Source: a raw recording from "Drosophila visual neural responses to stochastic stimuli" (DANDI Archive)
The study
The authors alter ion channel expression in single cell types of the fly motion-detection circuit and ask how the timing of excitatory and inhibitory inputs relates to the speed tuning of direction-selective T4 (light-edge) and T5 (dark-edge) cells. CT1 is an amacrine cell that inhibits T4.

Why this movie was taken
It is one of many recordings, not chosen for its content. By its label it is a genetic control: CT1 driver, no manipulation. The optic lobe of a living female fly was imaged by two-photon microscopy (930 nm); T4 and T5 carry GCaMP6f, brighter when calcium rises. Left: fluorescence. Right: dF/F against each pixel's 25th percentile in this clip, black -67.2% to white +410.6%. The clip covers 0 to 59.69 s in 195 frames, each averaging 4 raw frames (about 0.31 s; 13 Hz rate, the series header's 3 Hz taken as an error), from raw frames 1-780 of 12762. The session included sine-wave gratings, but stimulus type and times in this clip are not stored. No scale. Stored frames appear already motion-corrected: black margins and jumps can be artefacts, and 12 raw frames were moved back. Horizontal stripes or uniform flicker are probably stray stimulus light. No bleaching correction; orientation uncertain.

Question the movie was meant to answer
Does calcium in T4 and T5 cells change while the control fly views visual stimuli, and if so where and when?

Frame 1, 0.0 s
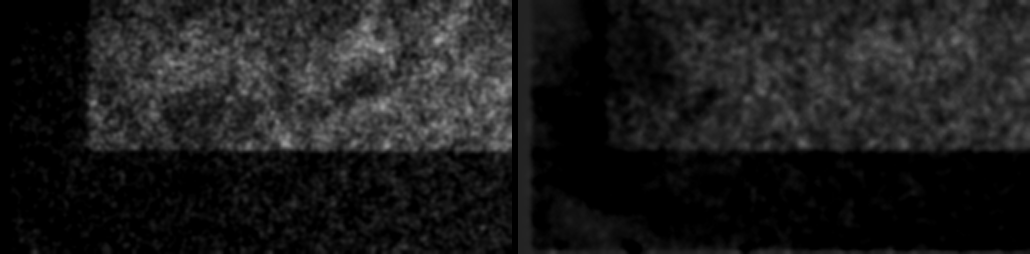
T4 and T5 are the first direction-selective neurons in the fly's visual pathway, and each of their many columnar copies samples a small patch of visual space. From other work, T4 dendrites in medulla layer M10 compute the motion of light edges and T5 dendrites in the lobula that of dark edges. Both send axons to the four lobula plate layers, one per preferred direction [PMC5582866]. Each cell combines excitatory and inhibitory inputs with different timing and positions, so motion one way depolarises it and opens voltage-gated calcium channels, and GCaMP6f brightens. CT1, a single wide-field amacrine cell with nearly independent local terminals, synapses on the null side of T4 and T5 dendrites [PMC7069908] and supplies part of T4's inhibition. Here CT1 is unaltered, so the recording probes normal responses to visual stimuli, whose type in this clip is not stored.

At the start, the labelled neurites show only diffuse, grainy fluorescence, with slightly brighter patches around darker gaps that may be poorly labelled neuropil or tracts. No terminal or layer stands out in dF/F, so I see no localised calcium response. The modest, even elevation across the block could be stray light or misregistration as easily as activity. The block's straight edges, with below-baseline dF/F beyond them, fit a motion-correction shift rather than tissue borders or silenced cells, so this frame is a poor measure of rest.

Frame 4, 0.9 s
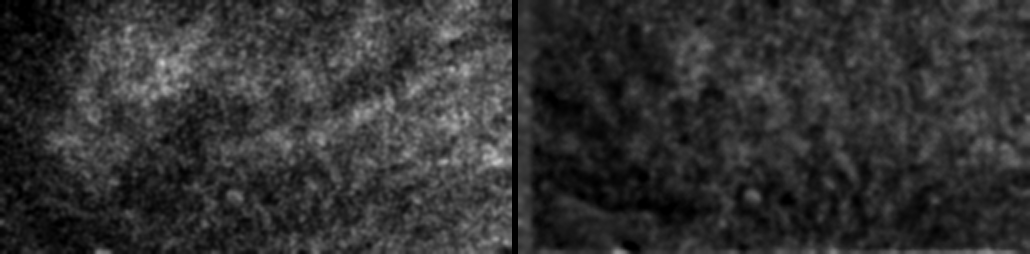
A small group of T4/T5 neurites may have taken up calcium briefly and then begun to clear it. Two neighbouring patches beside the unlabelled gap stood out in dF/F at about 0.3 s, were weaker but in much the same place at 0.6 s, and had nearly sunk into the surroundings by 0.9 s. A rise and fall over a few hundred milliseconds would suit GCaMP6f after a short depolarisation, perhaps as an edge crossed a few cells' receptive fields. The evidence is weak, though: the brain was still being shifted in the image, so bright neurites moving through the focal plane could mimic this, and no stimulus time is known.

The field is now filled, which supports reading the earlier straight borders as registration margins. An oblique, more fluorescent band and a patch across the darker gap now emerge, probably densely labelled neuropil. The band barely stands out in dF/F, so it reflects mostly resting GCaMP, not a response.

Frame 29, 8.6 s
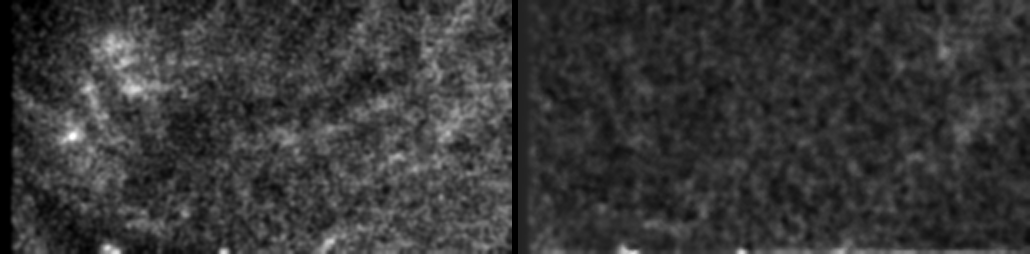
For most of this interval T4 and T5 show no clear response. The labelled neuropil mainly settles into the position and depth it will largely keep. The mottled patch beside the dark gap resolves into bright clumps and a small bright spot, probably clustered neurites or terminals. By 8.6 s these barely rise in dF/F, so their brightness is near its usual level in this clip: mostly resting GCaMP coming into the plane, not calcium entry. The below-baseline areas around them fade as the tissue settles, so they were displacement rather than inhibition.

At 8.6 s, two faint patches in the opposite, densely labelled region brighten in both fluorescence and dF/F, having been absent at 7.4 s. With the rest of the field flat, this is a better candidate for local calcium entry, perhaps in a few cells sharing a receptive-field area, but it needs to persist or recur.

The transient proposed at 0.3 s now looks more like motion, since weak dF/F elevations returned beside the gap while the tissue was still shifting.

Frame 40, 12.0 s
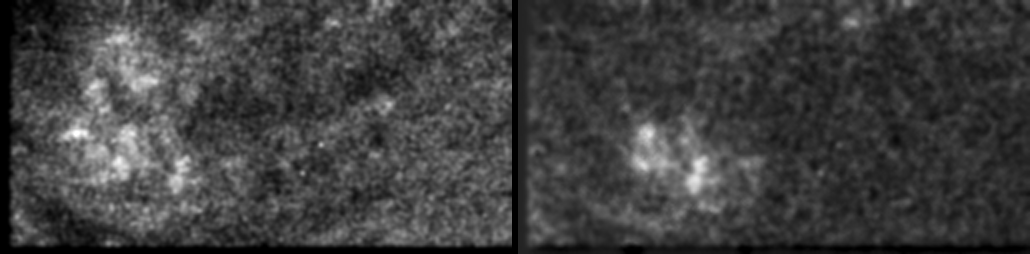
A compact group of T4/T5 neurites takes up calcium, the clearest response so far. At 11.7 s several small clumps just beside the resting-bright ones, near the dark gap, go from little signal to well over 200% dF/F. By 12.0 s they are already falling and a second group further out has become the strongest, so the activity has started to move away from the resting-bright clumps within 0.3 s. Those clumps keep their place and rise only by roughly 20%, so a shift of the whole tissue is unlikely, although a local change of depth is not excluded. The earlier thin dF/F lines here look more like edges of slightly displaced neurites.

Probably a few neighbouring columns were depolarised in quick succession, opening calcium channels in their dendrites or terminals. Since most of the labelled neuropil stays quiet, the drive seems local, as from an edge or a bar entering a small part of visual space. One step could still be spontaneous, and T4 cannot be told from T5 here.

The patches noted at 8.6 s were still faintly elevated at 9.2 s but then faded; a spot at the opposite margin rose near 9.8 s and was largely gone by 10.5 s. Both remain uncertain.

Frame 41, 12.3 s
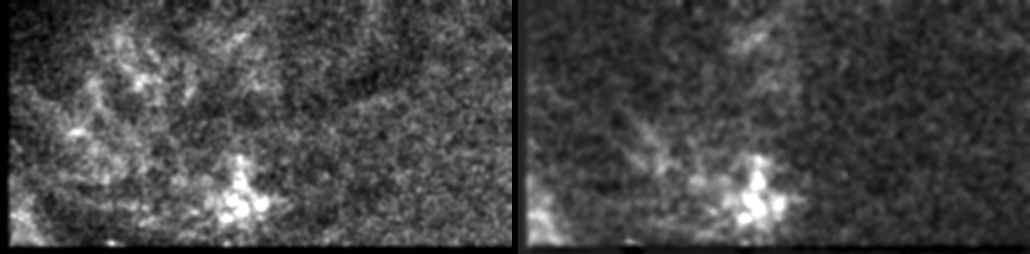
Calcium now rises in a different set of T4/T5 neurites while the first sets fall back. The clumps active at 11.7 and 12.0 s are down to about a half and two thirds of their peaks, and a tight cluster of spots further along the same neuropil, away from the resting-bright clumps, has gone from little signal to near the top of the dF/F scale within one 0.3 s frame. A separate patch at the near margin rises too, with a weaker one across the dark gap. The resting-bright clumps stay in place, which argues against a shift of the whole tissue.

Because these neuropils map visual space, this handover probably reflects an edge or bar moving from one group of columns to the next, with the extra patches perhaps being other layers or other parts of the map. The first groups' decline is within the reach of GCaMP6f, which loses calcium at roughly 1–5 per second at room temperature in vitro [PMC5138832], so no change of depth is needed to explain it. The sequence makes a visual drive likelier than at 12.0 s, but it does not yet prove it.

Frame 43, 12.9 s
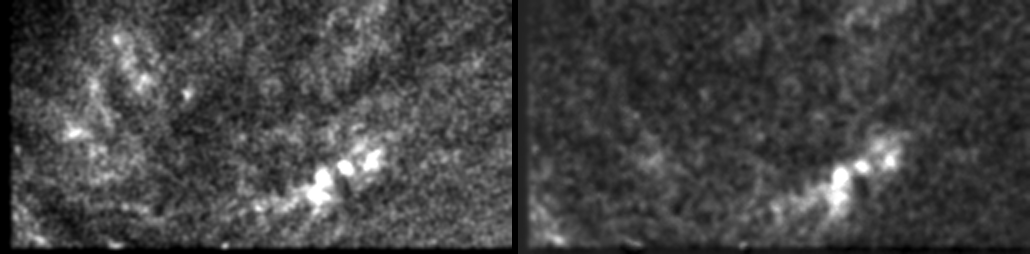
Calcium entry sweeps along the neuropil as successive groups of T4/T5 neurites respond and recover. The cluster active at 12.3 s dims as a chain of clumps beyond it lights up, and by 12.9 s the peak has moved to clumps further along, leaving a fading tail. A clump at the chain's leading end stays in place and is still strong at 12.9 s, while clumps behind it sink where they are. So fixed neurites switch on in turn; this is not one bright structure drifting. The resting-bright clumps hold still, which makes tissue motion unlikely.

This is what retinotopic columns should do as an edge or bar crosses their receptive fields, each depolarising briefly before calcium is cleared. The weaker patch across the gap also fades while a faint one appears further along in the same direction, perhaps a second layer mapping the same stimulus. The near-margin patch falls back without clearly advancing.

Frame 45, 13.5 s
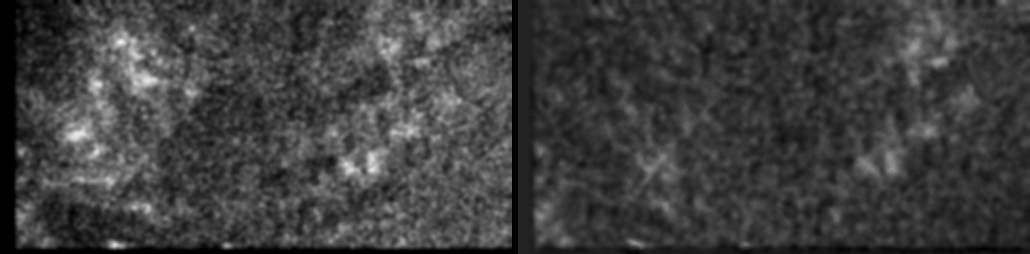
The response wave reaches the far part of the chain and then weakens sharply. At 13.2 s the rear clumps of T4/T5 neurites have mostly cleared, while the leading pair is still strongly active and calcium rises in a thin stretch just beyond it. By 13.5 s the same pair is still visible in place but only weakly elevated, with fainter patches further along in the same direction. The sweep probably continues into cells that are driven less, or that lie mostly outside this plane; the stimulus edge leaving their receptive fields or stopping would also fit.

Across an unlabelled strip, a second stretch of neuropil brightens modestly from 13.2 s and stays elevated at 13.5 s. It lies further along than the patch seen there at 12.3 s, so this stretch seems to carry its own wave in the same direction, perhaps as another layer or map of the same visual space.

The pair loses about 60% of its signal within one 0.3 s step. That is quick, but still within GCaMP6f's own decay range [PMC5138832], so calcium clearance alone can explain it once the drive ends. The resting-bright clumps keep their arrangement throughout.

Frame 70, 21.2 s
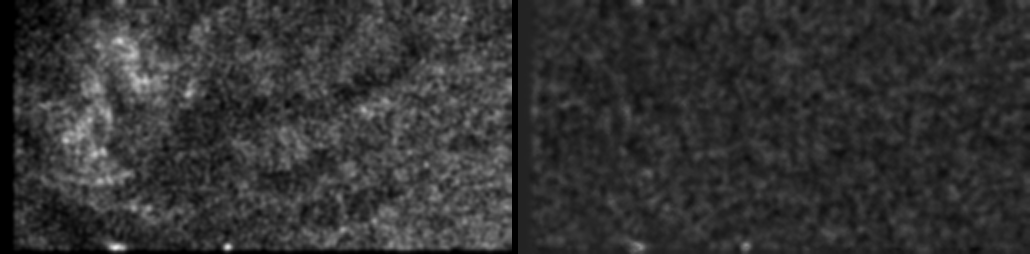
The T4/T5 neurites return to rest and stay there. The leading pair, the patches beyond it and the stretch across the unlabelled strip are all near baseline by 14.8 s, while the first clumps to respond, beside the dark gap, and the near-margin corner keep a faint trace a second or two longer. I see no second sweep up to 21.2 s. Calcium has presumably been cleared by pumps and buffering once the excitatory drive ended.

The active clumps now merge into the dim neuropil, while the resting-bright clumps remain in place and near baseline. The responding neurites therefore have low resting calcium and lit up through calcium entry rather than by coming into focus.

A lone sweep suits one passing edge, or a brief or slow grating, followed by a blank or a direction these cells do not prefer. Sustained repetitive drive of these cells looks unlikely. A faint patch at 20.0 s, accompanied by thin displacement-like lines, is gone by 21.2 s and is not convincing activity.

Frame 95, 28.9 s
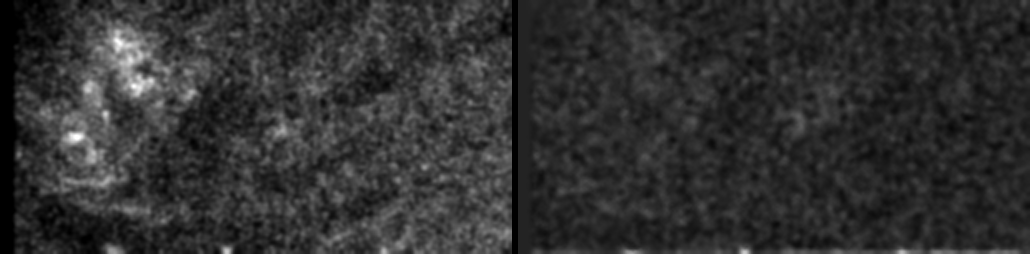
T4/T5 neurites carry a second calcium wave, about 12.5 s after the first and in the same direction, away from the resting-bright clumps. At 24.3–24.6 s a faint group beside the end of the dim neuropil rises, together with patches across the unlabelled strip. By 24.9 s the activity has moved to clumps far from the resting-bright ones, which reach the top of the dF/F scale at 25.2 s, and they are nearly at rest by 26.5 s. Across the unlabelled strip the weak response also shifts outward and lingers until about 26.5 s. The chain follows the strip used at 12.9 s, and the tissue hardly moves, so calcium entry in successive columns explains this well.

The wave skips the clumps beside the dark gap that opened the first sweep, so fewer or different cells are driven this time. The diffuse rise over the blurred resting-bright clumps at 23.7 s just precedes it; a focus change and a weak start of the wave both fit.

Five other control flies of this dataset also respond within about a second of both times. That is hard to explain by spontaneous activity and points to a shared visual stimulus, a moving edge or bar being the simplest. From 28.0 s the upper resting-bright clumps rise slightly, and at 28.9 s a faint patch nearer the chain does too, both too weak to call.

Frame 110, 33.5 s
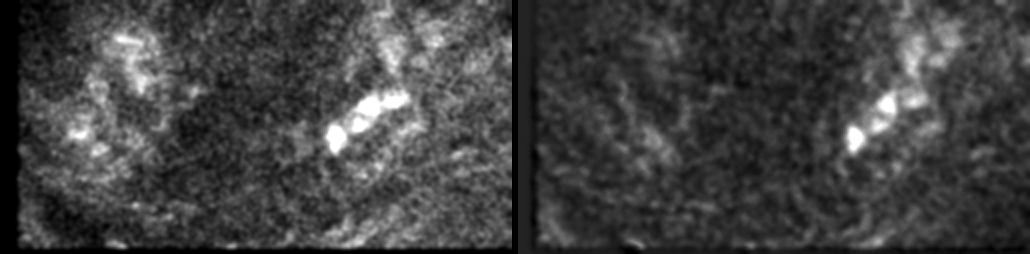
T4/T5 neurites begin a third response, now starting at the far end. From 32.6 s calcium rises at the far end of the stretch across the unlabelled strip, and at 32.9, 33.2 and 33.5 s its peak lies successively nearer the resting-bright clumps. At 33.5 s a chain of clumps in the dim, low-resting-calcium neuropil lights up too, the nearest close to the top of the dF/F scale. The chain is brightest at its end toward the resting-bright clumps. The second stretch thus already shows a sweep toward those clumps, opposite to the two earlier ones, and the chain is probably joining it.

Both stretches active together suit two layers, or two parts of the map, driven by one stimulus. An oblique streak at the near margin brightens at 32.9–33.2 s and fades after. It may be a third such place, but it lies against the registration margin, and thin dF/F lines over the resting-bright clumps show that the tissue moves a little. That movement is far smaller than the advance of the wave and would hardly create such bright clumps.

The onsets are now roughly 12–13 and 8–9 s apart, so repeated stimulation is likely but not strictly periodic for these cells, perhaps because directions or speeds vary. The faint patch at 28.9 s faded by 31.4 s and was not the start of this response.

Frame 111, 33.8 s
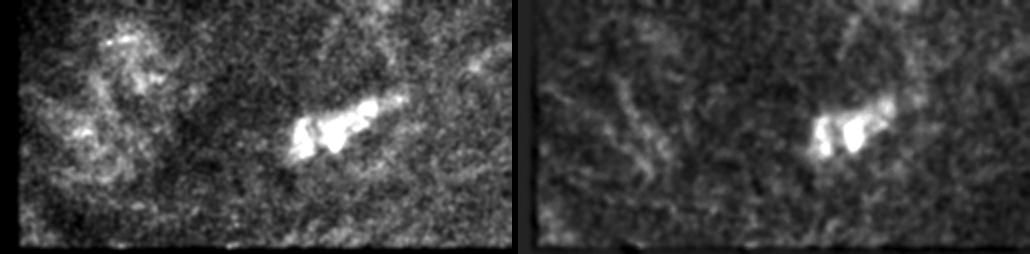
Calcium entry sweeps through the T4/T5 neurites again, this time toward the resting-bright clumps. The clump that led the chain at 33.5 s stays in place and remains near the top of the dF/F scale, and a new pair lights up just ahead of it from near baseline. Behind it, the rear clumps weaken. Across the unlabelled strip, the second stretch weakens at its far end while a part nearer the resting-bright clumps begins to rise. This supports successive activation of columns in both stretches.

The earlier sweeps ran away from the resting-bright clumps, so the stimulus probably moved the opposite way this time. The wave also uses different tissue: this chain borders the unlabelled strip, whereas the outward waves ran in a parallel strip further from it, although the resting-bright clumps have moved far less than that offset. Adjacent lobula plate layers with opposite preferences, layer 1 with 2 or layer 3 with 4 [PMC5582866], would give such a pattern. The layers cannot be identified here, and a change of depth could contribute. The thin dF/F lines over the blurred resting-bright clumps show that the tissue still shifts, which may exaggerate some fading but not the ordered advance.

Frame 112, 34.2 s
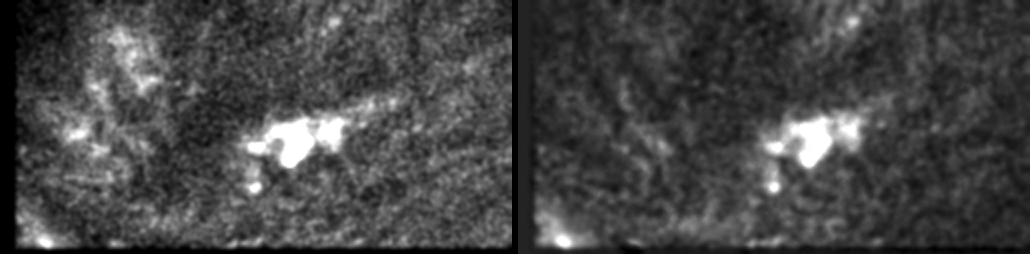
The calcium wave in the T4/T5 neurites advances again toward the resting-bright clumps. The pair that had just lit up at 33.8 s grows into a broad, saturated peak. The clump that led before it stays active but is clearly weaker, and the chain further back has mostly faded. Two small spots ahead, one continuing the chain and one off to its side, rise from near baseline. The tissue shifts slightly the same way, but by much less than the wave advances, and the thin dF/F lines over the resting-bright clumps weaken. This strengthens the case for a moving edge or bar recruiting neighbouring columns in turn. The side spot, joined by a faint stalk, is probably part of a branching arbor or another column.

Calcium also rises in a small spot across the unlabelled strip and in a compact spot in the near-margin corner, beyond the resting-bright clumps. These are perhaps other layers or map positions seeing the same stimulus, although the corner spot lies against the registration margin and is less secure.

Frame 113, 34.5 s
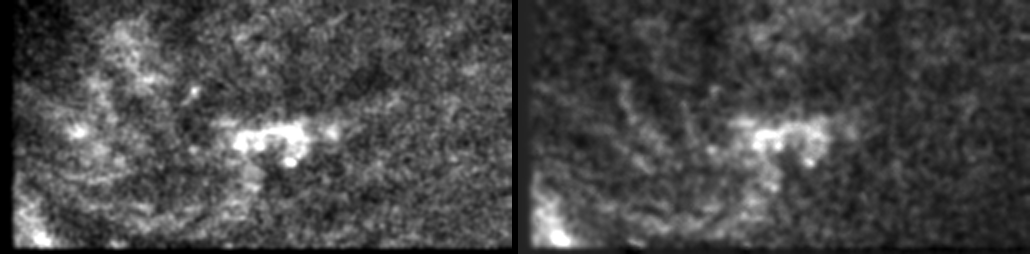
The calcium wave in the T4/T5 neurites takes another step toward the resting-bright clumps. The spot just ahead of the peak at 34.2 s is now a tight cluster near the top of the dF/F scale, and a weaker patch has begun to rise beyond it. The former peak stays in place but has dropped by about a third, no longer saturated, and the clump behind it is down to less than a third of its own maximum. The neurites thus depolarise and recover in turn, as columns would when an edge crosses their receptive fields.

The side spot dims while its stalk stays faintly raised. The spot across the unlabelled strip gives way to weak, diffuse patches further in the direction of the wave, probably a second map following the same stimulus.

The corner response persists and spreads along the near margin, so it is less likely to be a one-frame artefact, and the same corner responded during the first sweep. Thin dF/F lines return over the resting-bright clumps, with curved streaks below them; slight tissue displacement probably explains these, but the chain's decay is no faster than GCaMP6f allows.

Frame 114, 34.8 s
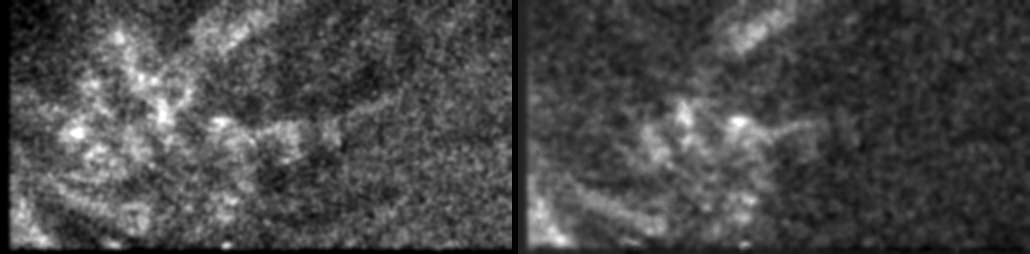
The calcium wave reaches the edge of the resting-bright clumps and weakens as it arrives. The T4/T5 patch that was just rising beyond the peak at 34.5 s is now the strongest point of the chain. The cluster behind it has fallen to roughly half, leaving a thin, fainter stretch, and fresh spots rise further ahead, among or beside the resting-bright clumps, including the clumps beside the dark gap where the first sweep began. The order still fits an edge recruiting neighbouring columns in turn.

Across the unlabelled strip, the diffuse patches of 34.5 s give way to a clear oblique band that brightens in both fluorescence and dF/F. Its peak has moved toward the resting-bright clumps in step with the main chain, which supports a second layer or map following the same stimulus.

The tissue has barely moved sideways, and a halving within 0.3 s is within GCaMP6f's range, so clearance can explain the old cluster's fall. The resting-bright clumps look sharper and rise by about 30%. A small depth change or modest calcium entry could do this, which leaves the spots among them and the oblique streak near the corner less certain than the advancing patch.

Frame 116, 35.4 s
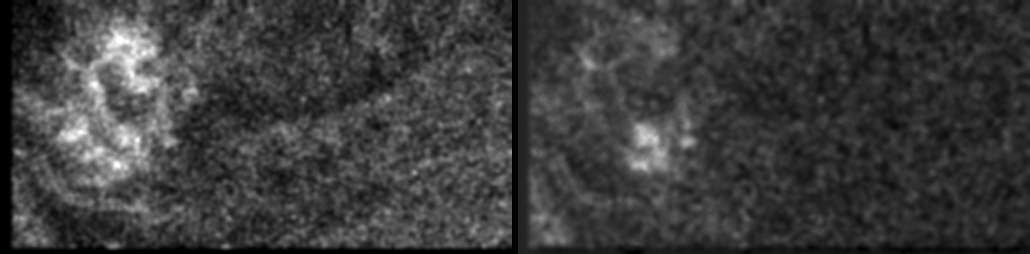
The calcium wave has now crossed into the edge of the resting-bright neuropil and begun to decline. At 35.1 s the T4/T5 chain leading up to it is nearly at rest, while a compact cluster beside the dark gap, already raised at 34.8 s, is the strongest response. It holds its place and dims by about a quarter by 35.4 s, a decay that suits GCaMP6f. A thin stretch nearby fades with it. These are the clumps with which the 12 s sweep began, so the two waves, though they used different strips, share this end, as motion in opposite directions over the same part of visual space would require.

The resting-bright clumps also brighten, by about half at 35.1 s and somewhat less at 35.4 s, and form the same ring around the gap as at 11.7 s. Since the ring appears both times the wave is here, modest calcium entry in these clumps is likely, although a repeated small depth change is not excluded. The oblique band across the unlabelled strip halves at each step from 34.8 s, like the chain, so it was probably a calcium response. The near-margin streak and the corner fade too.

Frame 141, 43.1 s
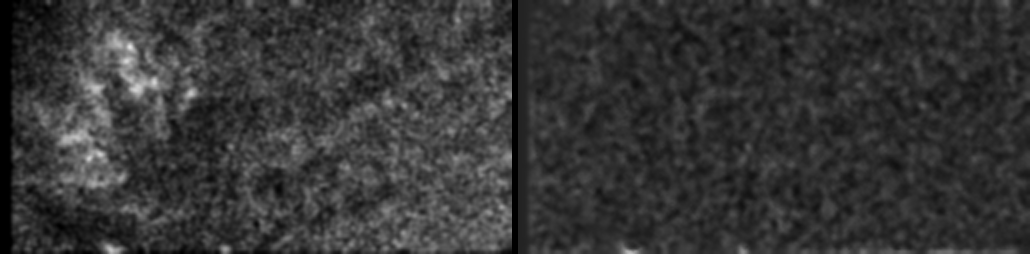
The T4/T5 neurites finish the third response and return to rest. The cluster beside the dark gap loses most of its signal within a second of its peak, then declines more slowly: it is still clearly raised at 36.6 s, lower at 37.8 s, and back near baseline only by about 39–40 s. Its clumps sink into dim neuropil in fluorescence, so these neurites have low resting calcium and had lit up by calcium entry. The fast phase suits GCaMP6f; the slow tail is longer than the indicator needs, so calcium probably stays a little raised here, in terminals or in the neighbouring neuropil, after the strong drive ends.

I see no new sweep up to 43.1 s. The quiet suits a pause, or motion these cells do not prefer; it cannot show whether CT1 is inhibiting T4.

The resting-bright clumps follow the same course, fading from their raised level over several seconds as the ring around the gap opens and dims. This shared slow decay favours some calcium entry there too, though a slow change of depth could look alike. The spots at the near margin hug the registration edge and are not convincing activity.

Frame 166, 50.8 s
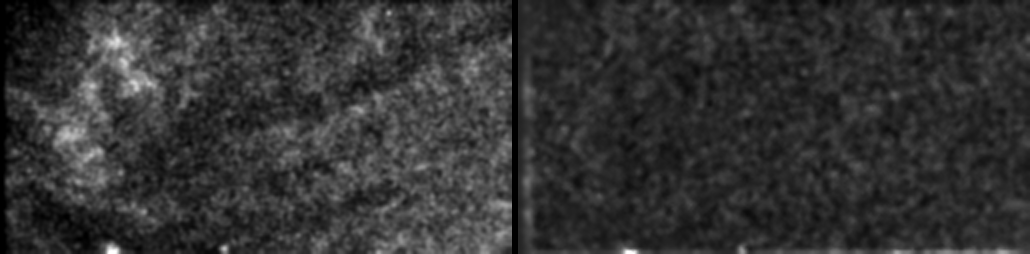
The T4/T5 neurites carry a fourth calcium wave, again toward the resting-bright clumps. They are near baseline at 45.8 s. At 46.2–46.5 s calcium rises at the far end of the chain and in the facing part of the stretch across the unlabelled strip, with a thin stalk partly bridging the two. At 46.8 s the peak lies further in, at 47.1–47.4 s it is weaker and nearer the resting-bright clumps, and by 47.7 s only faint patches reach their border. Both stretches advance together. The resting-bright clumps keep their place and stay near baseline until the wave arrives, so this is local calcium entry, not tissue motion.

The wave runs in the strip bordering the unlabelled one, as the third did, and not in the outer strip of the first two. A second pair of matching direction and strip makes adjacent direction-selective layers likelier. Only traces remain at 48.3 s, a clearance that suits GCaMP6f, and this wave, like the second, barely drives the clumps beside the dark gap.

Onsets now fall roughly 12–13, 8–9 and 13–14 s apart. Five other control flies also respond near 33–35 and 46–48 s, so a shared stimulus sequence is much likelier than spontaneous activity. The stalk suggests that branches or axons may link the stretches. At 50.8 s the second stretch is faintly visible again, but its dF/F is too weak to call a response.

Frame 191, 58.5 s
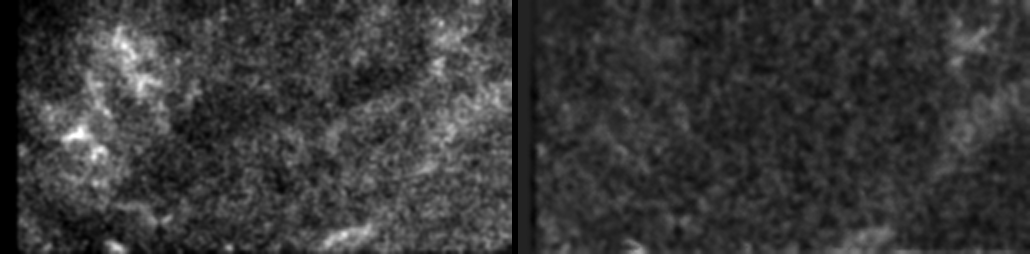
The T4/T5 neurites show one small local response and then begin another at the end of the interval. At 52.6–52.9 s calcium rises at the edge of the upper resting-bright clumps, beside the dark gap, to more than double the local baseline. A weaker, diffuse rise in those clumps and a thin spot lower down go with it, and all are nearly gone by 53.8 s. The tissue elsewhere holds still, so local calcium entry is likelier than a focus change. It does not spread along either strip, as if only a few columns, or cells with another preference, were driven.

From 54 to 57.2 s the field is quiet. From 57.5 s a small group of clumps far from the resting-bright ones brightens in fluorescence and dF/F, as do an oblique band facing it across the unlabelled strip and a streak at the near margin, strongest at about 58.2 s. The same three places rose together at 8.6–9.5 s and again just before the third wave, so this is a recurring pattern rather than a chance event. Other control flies also become active near both 8.5 and 57–58 s, which suits a repeating stimulus passing through several layers or maps.

However, the tissue has also shifted: the registration margin widens and the resting-bright clumps sharpen, so neuropil entering the plane may add to the rise. It is moderate and has not yet advanced along the chain.

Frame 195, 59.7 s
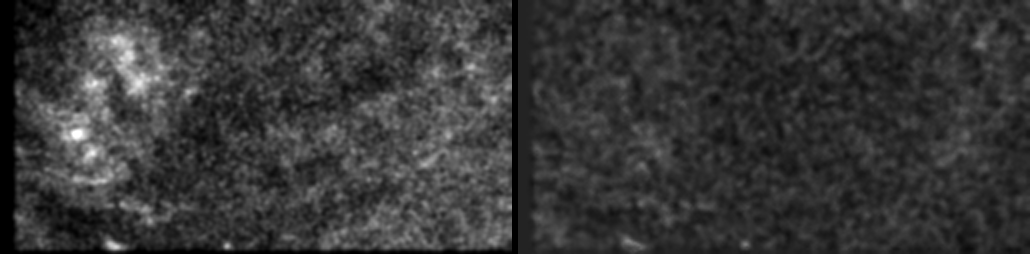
The T4/T5 neurites let the fifth response fade without passing it along the chain before the clip ends. The clumps far from the resting-bright ones stay in place and dim stepwise, leaving only a faint spot at 59.7 s. Across the unlabelled strip, the band's far end weakens first, while the end nearer the resting-bright clumps lasts until about 59.1–59.4 s before also fading. It peaked near 58.2 s and declines over more than a second, slower than single clumps did in the sweeps, so the drive probably lasts longer here. The near-margin streak fades in parallel, and the registration margin narrows only at 59.7 s, so displacement may still explain part of it. A similar weak pattern at 8.6–9.5 s came about 3 s before the first sweep; the clip stops before it could show whether one follows now.

Over the clip, calcium sweeps along the neurites four times: twice away from the resting-bright clumps (about 12 and 24–25 s) and twice toward them (about 33–35 and 46–48 s), in two parallel strips. Stimulus-driven activity is by far the likeliest cause, since other control flies respond at the same times. Without the stimulus record, neither its form nor CT1's contribution can be tested here.

